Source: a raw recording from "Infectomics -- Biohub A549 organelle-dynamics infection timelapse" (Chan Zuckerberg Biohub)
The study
Live A549 human lung adenocarcinoma cells carrying a fluorescent reporter are imaged over time on Mantis, a correlative label-free and light-sheet microscope. With this marker, uninfected controls (8 fields) and dengue virus at MOI 5 (8 fields) were filmed.

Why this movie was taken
It is one field of a systematic collection following organelle dynamics during infection, not chosen for what it shows; it may be uneventful. These cells received dengue virus at MOI 5. Top panel: fluorescence, green = G3BP1 (cytosolic; gathers in stress granules), magenta = mCherry viral infection sensor. From general knowledge, not the record, such sensors are anchored in the endoplasmic reticulum and move into the nucleus once cut by the viral protease. Bottom panel: label-free phase of the same field, one plane. 125 frames, 10 min apart, 4.5 to 25.17 h after infection (taking the archive's 'hours post perturbation' as the first frame); 0.177 µm per pixel. Fluorescence is a projection that may not span the cells' whole depth, shown with gamma 0.7; the brightest parts can saturate. No correction for bleaching, drift or focus. Fields of one well may overlap.

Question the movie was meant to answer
Do the distributions of G3BP1 and the sensor, and the cells' appearance in phase, change over these hours, and if so when and in which cells?

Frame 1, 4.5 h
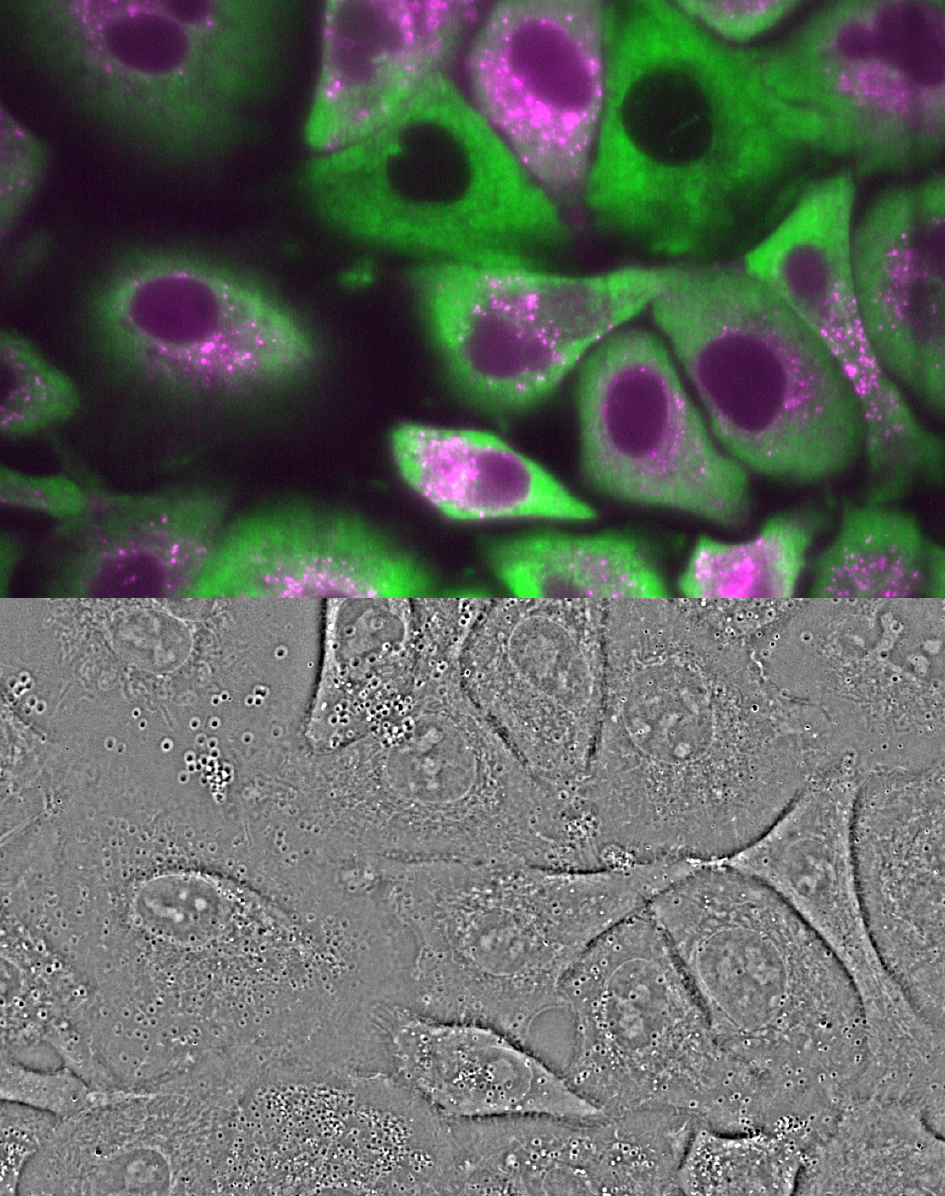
These A549 lung epithelial cells are being watched early in dengue infection, and at 4.5 h they show no clear response. Dengue's RNA genome is translated and replicated on ER membranes, where its NS2B-NS3 protease cuts the viral polyprotein. The sensor exploits that protease: generally, such reporters sit on the ER until cleavage frees mCherry to enter the nucleus. G3BP1 is an RNA-binding protein that condenses with stalled mRNAs into stress granules when translation initiation is blocked, a response dengue is known from other work to dampen.

G3BP1 is spread through the cytosol and excluded from nuclei, with no stress granules, so translation is probably not broadly arrested. The sensor lies around nuclei as haze and bright puncta, perhaps reporter clustered in ER or accumulated in lysosomes. Sensor-bearing nuclei already carry a faint, even signal, which could be leaky reporter or ER above and below the nucleus in the projection; infection will have to show as a rise over this baseline. Two neighbouring cells with strong G3BP1 have almost no sensor and dark nuclei, so they cannot report protease activity. In phase, the cells are mostly well spread, with intact nuclear outlines, prominent nucleoli and many small refractile granules, probably lipid droplets and vesicles.

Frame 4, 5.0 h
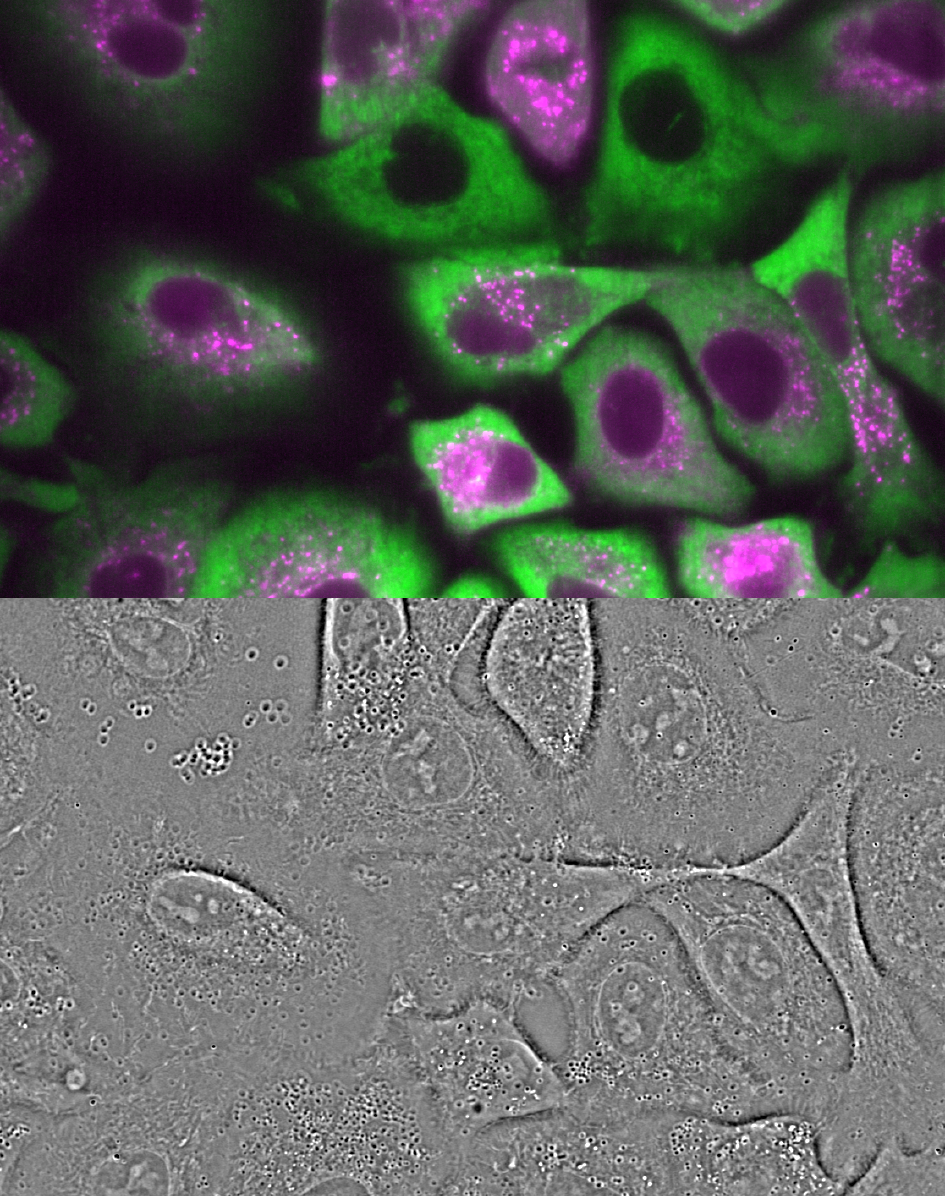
One cell, wedged between the two cells that lack sensor, is probably entering mitosis. Its nucleoli and nuclear outline fade in phase by 4.8 h, and by 5.0 h it has pulled in its trailing process and rounded up. The smooth nucleus seen in fluorescence has been replaced by a small, irregular dark bar ringed by sensor puncta. This fits nuclear envelope breakdown, with condensed chromosomes excluding both reporters and vesicles crowding around the spindle region. Rounding before death is the alternative, but there is no blebbing or fragmentation. Because breakdown removes the barrier the sensor relies on, mixing of mCherry into the nuclear region here does not report protease activity.

Elsewhere the epithelial cells only crawl and reshape: the small sensor-rich cell draws in its pointed ends and becomes more compact. Their nuclei keep the baseline sensor level and G3BP1 stays diffuse, so neither detectable sensor cleavage nor stress granule assembly has begun.

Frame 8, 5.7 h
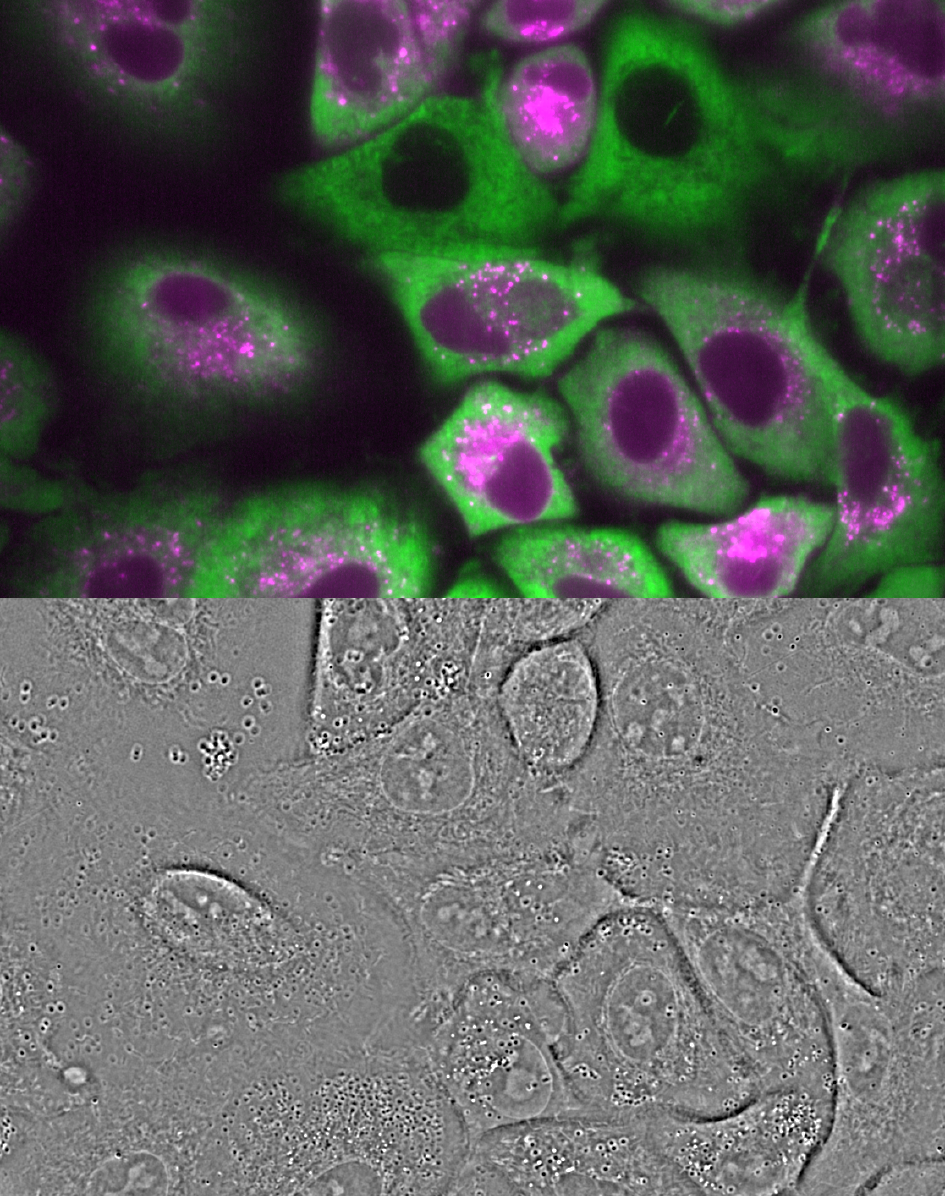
The rounded cell completes mitosis, which settles the earlier choice between division and death. By 5.2 h its chromosomes lie as a bar across a rounded body held by fine retraction fibres. By 5.3 h a furrow pinches it in two, and by 5.7 h the fully visible daughter has a smooth nucleus again excluding G3BP1, with sensor puncta gathered beside it. This fits nuclear envelope reassembly, with vesicles probably drawn together around the centrosome. Early infection has not blocked division in this cell, though whether it is infected is unknown.

The spindle-shaped cell also migrates: its nucleus advances about 20 µm behind the sensor-bearing vesicles, while its G3BP1-rich rear drains and narrows to a thin tail. That local loss of G3BP1 signal is cytoplasm moving with the cell, not condensation.

Nowhere do stress granules form, and nuclear sensor shows no clear rise, so detectable protease activity is still absent.

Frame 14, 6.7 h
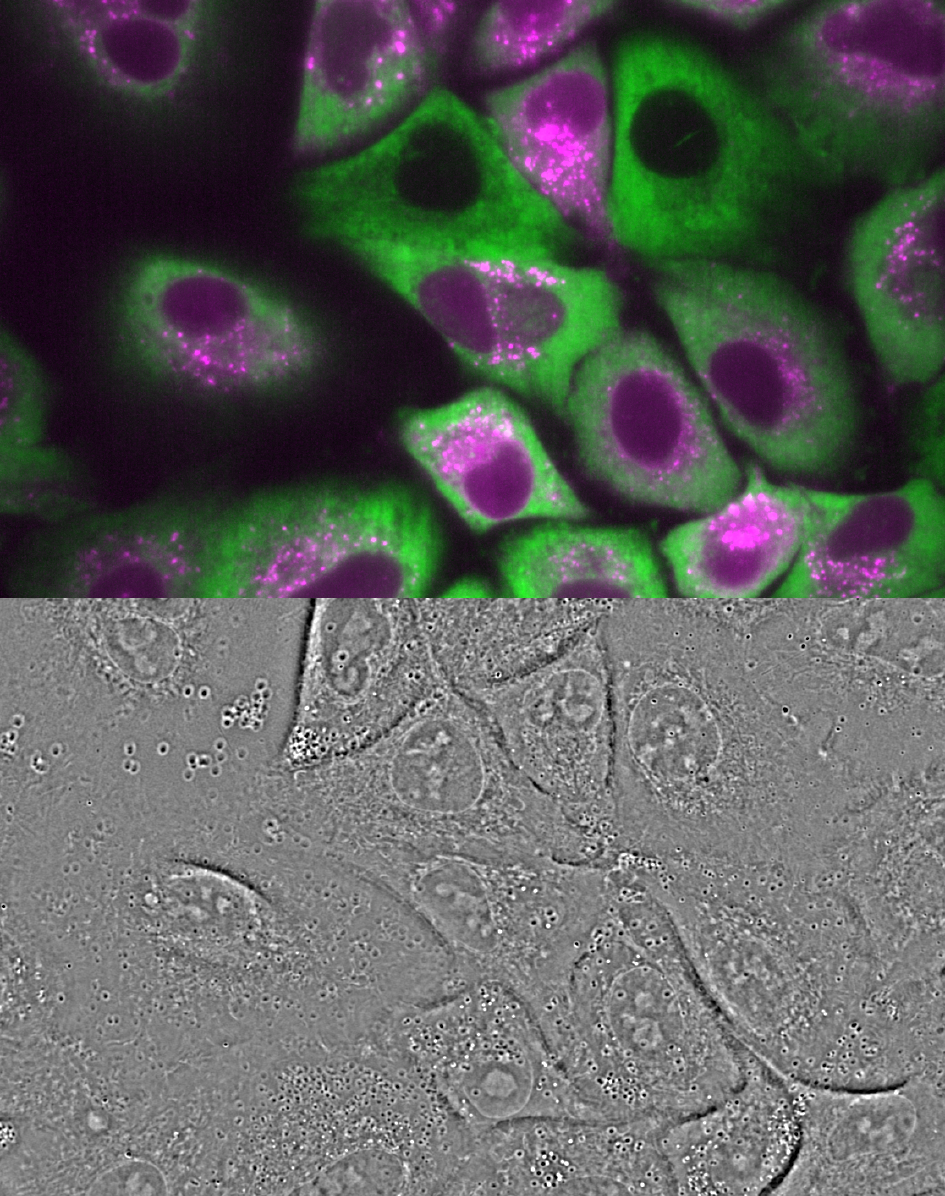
The new daughter cell is returning to interphase. It flattens from an oval into a wedge between the two sensor-lacking neighbours, and by 6.7 h it reaches a thin process toward the cells below. Its nucleus roughly doubles in area and prominent nucleoli return in phase, which fits chromatin decondensation, nuclear import and restarting ribosomal RNA synthesis. Sensor puncta disperse from a tight cluster as the cytoplasm spreads. Its nucleus holds some mCherry, but reporter trapped during division could explain this, so it is not evidence of protease cleavage.

The spindle-shaped cell finally frees its rear. Its tail thins at 5.8 h and is gone by 6.0–6.2 h, leaving small G3BP1-containing remnants, probably shed membrane-bound cytoplasm rather than stress granules. Rear adhesions probably failed under contractile tension, letting the cell shorten and move against the small sensor-rich cell.

Elsewhere G3BP1 stays diffuse and nuclear sensor near baseline, so neither stress granules nor detectable protease activity has appeared by 6.7 h.

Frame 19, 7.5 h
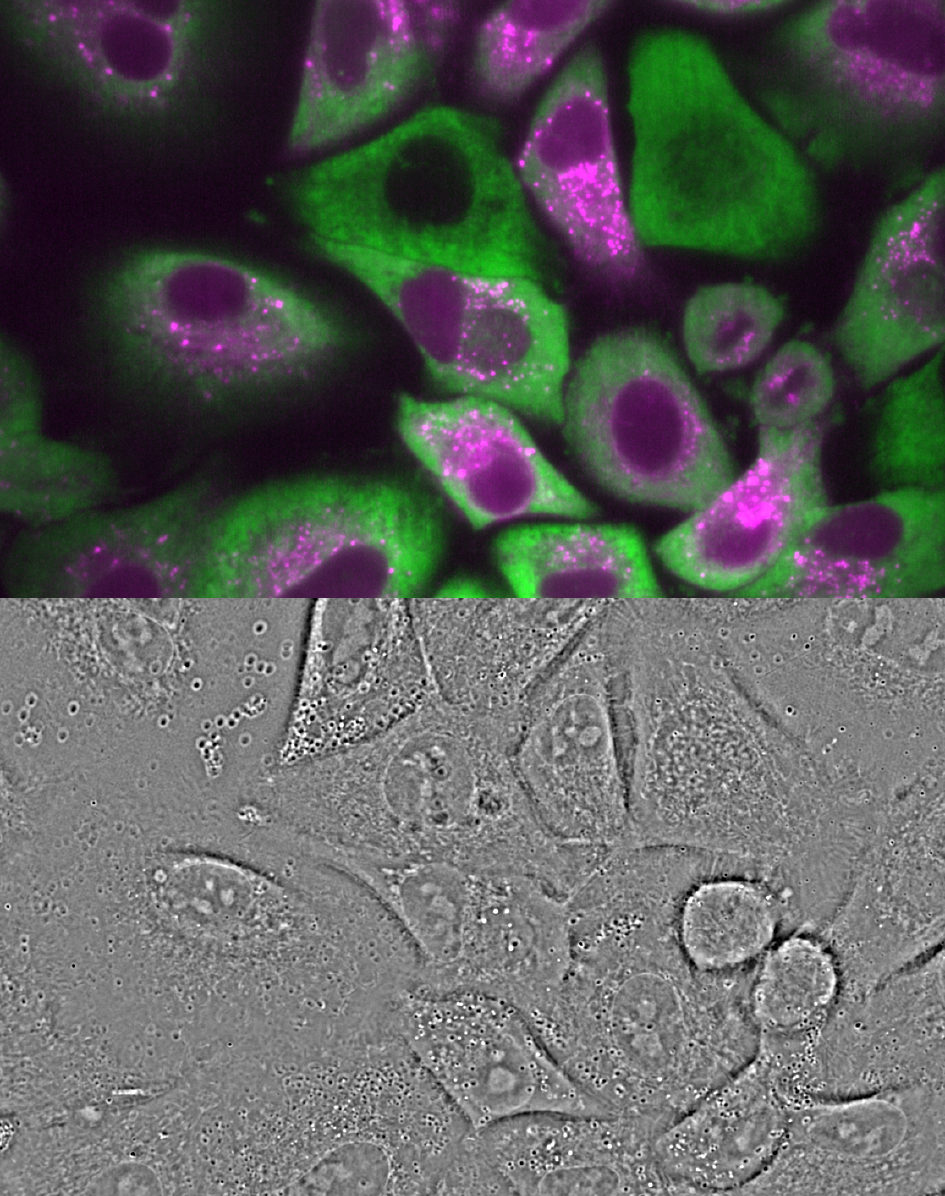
A second sensor-bearing cell, beside the oval cell, divides within about 40 minutes. At 6.8 h its nucleus is intact with sensor gathered along one side. By 7.0 h it has pulled in its edges and both reporters mix through the former nucleus, so its envelope has broken down. Chromosomes form a dark plate flanked by sensor puncta at 7.2 h and separate by 7.3 h, and two round daughters are nearly pinched apart at 7.5 h. The small sensor-rich cell below extends a process toward the vacated space, probably because retraction freed substrate.

The right-hand sensor-lacking cell is probably next. Its nucleoli fade in phase by 7.3 h, and at 7.5 h G3BP1 floods its nuclear region as its edges draw in, which fits envelope breakdown at mitotic entry. This is not viral relocalization of G3BP1.

Other nuclei stay near baseline for sensor and G3BP1 remains diffuse, so the culture is still proliferating without stress granules or detectable protease activity.

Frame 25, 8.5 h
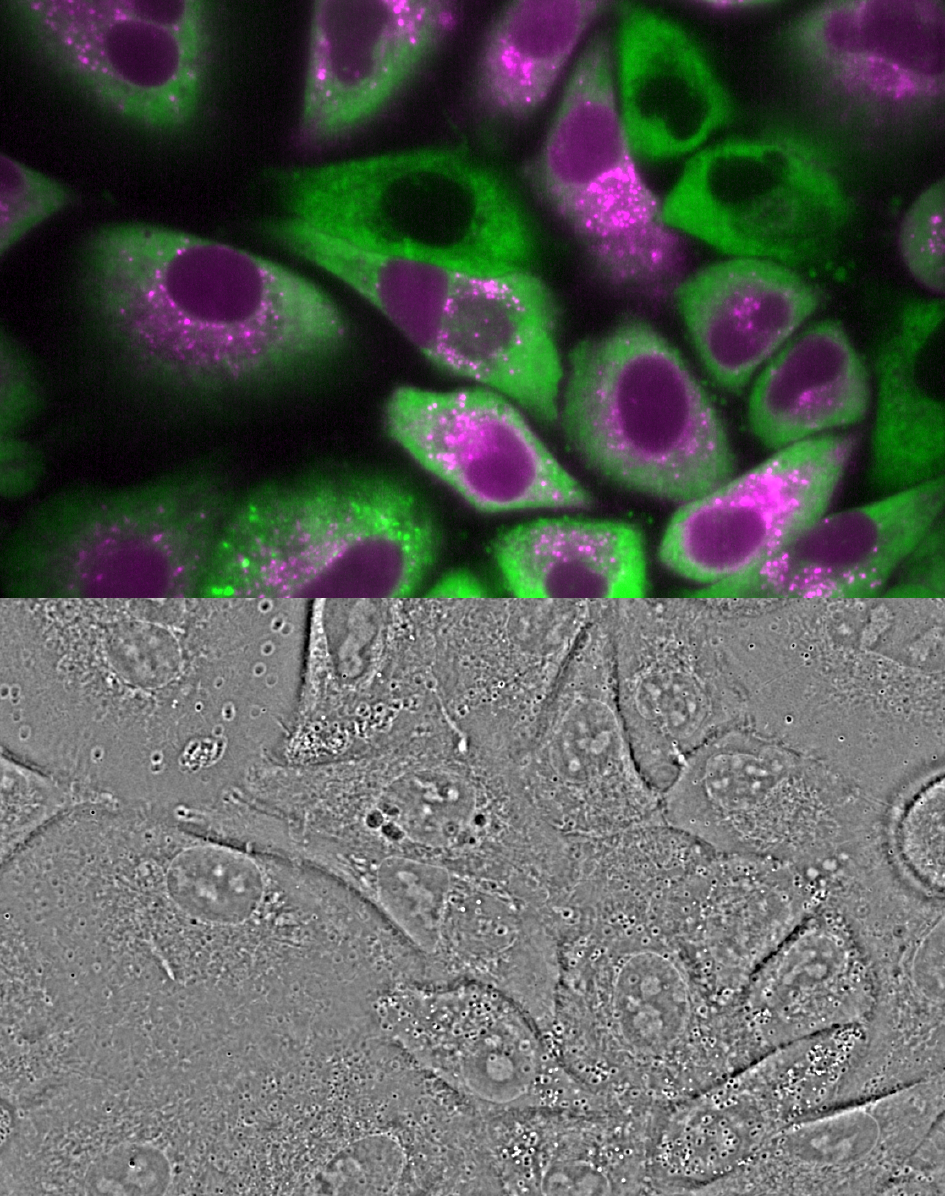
The sensor-lacking cell completes the division suspected at 7.5 h. By 7.7 h its chromosomes form a plate that excludes G3BP1, at 7.8 h a furrow pinches it in two, and by 8.5 h both daughters are spreading with G3BP1-free nuclei, showing that their nuclear envelopes have resealed. The previous pair of daughters flatten side by side and recover nucleoli. The cell at the right edge pulls in and rounds from 8.0 h, probably entering mitosis too, though it is cut off by the field.

The new event is in the large cell at the lower edge, below the small sensor-rich cell: bright G3BP1 puncta appear at 8.3 h and multiply by 8.5 h, mostly in its outer cytoplasm and distinct from sensor vesicles. This could be the first stress granule assembly, following a local block in translation initiation. A change in the imaging is an alternative, because G3BP1 sharpens in other cells at 8.3 h and the sensor background drops then in this field and in uninfected wells alike; persistence would decide. Its nucleus shows no clear sensor rise, so the puncta cannot yet be tied to viral protease activity.

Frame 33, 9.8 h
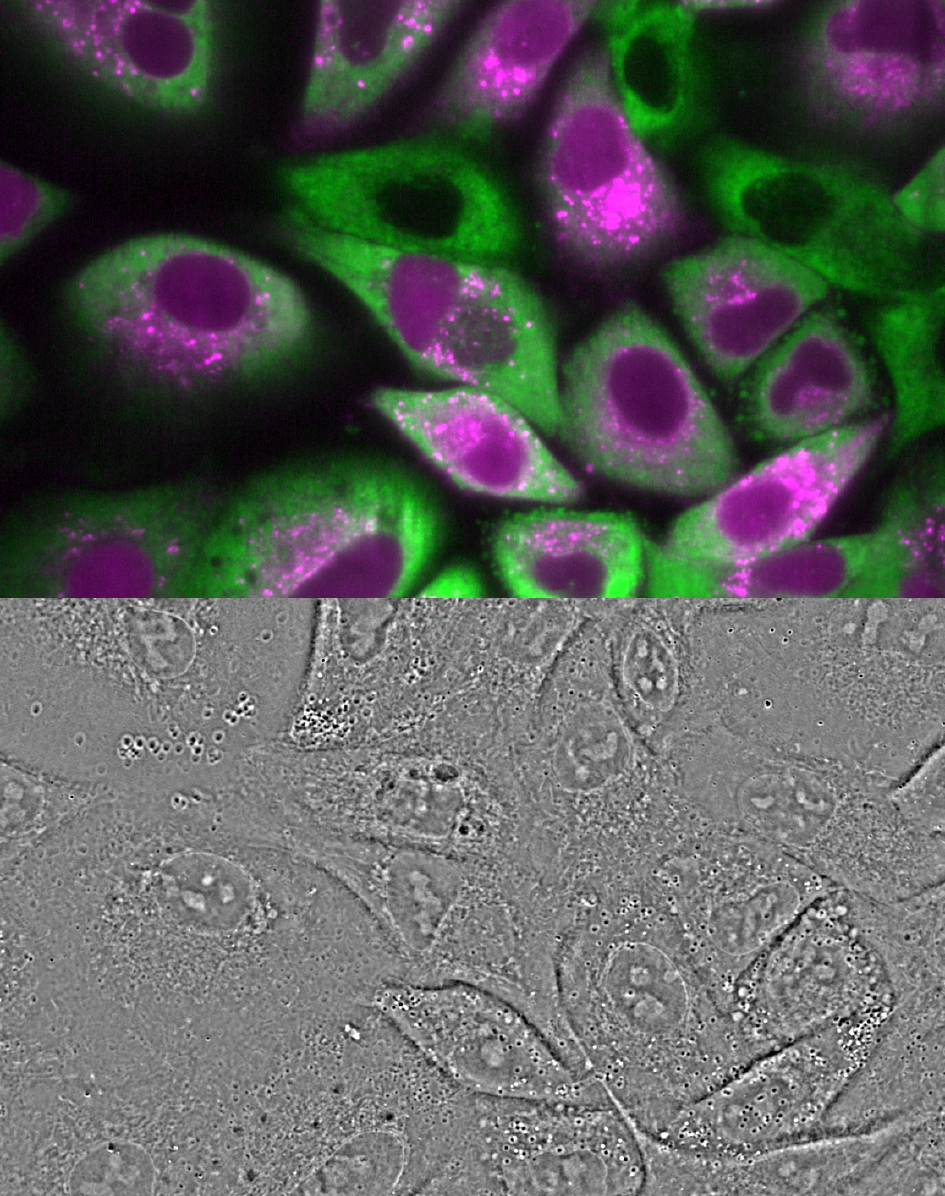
The large lower-edge cell's G3BP1 puncta do not persist: they are still bright at 8.7 h but gone by 8.8 h, leaving diffuse G3BP1 through 9.8 h. Brief stress granules that dissolved as translation resumed could do this, but small G3BP1-containing bodies at other cells' margins also vary with focus, so peripheral structures leaving focus are at least as likely.

The newest sensor-lacking daughters spread and move apart; the lower one's G3BP1 dims, probably because the same protein lies in a flatter cell. The older sensor-bearing daughters' nuclei become indented around clustered sensor vesicles, probably gathered at the centrosome. The rounded cell at the right edge appears two-lobed by 9.2 h and an angular cell is spreading there by 9.8 h, which supports mitosis, though most lies outside the field.

Nuclear sensor begins to rise in two cells. Between 8.5 and 9.8 h it gains about half in the central cell, which borders the older sensor-lacking cell, and in the lower-left cell, while most other nuclei change little. Early protease cleavage would do this, and in other dengue-infected cells a similar reporter starts moving into nuclei at about 8 h (PMC9640912). The change is still small enough for accumulation or cell shape to contribute.

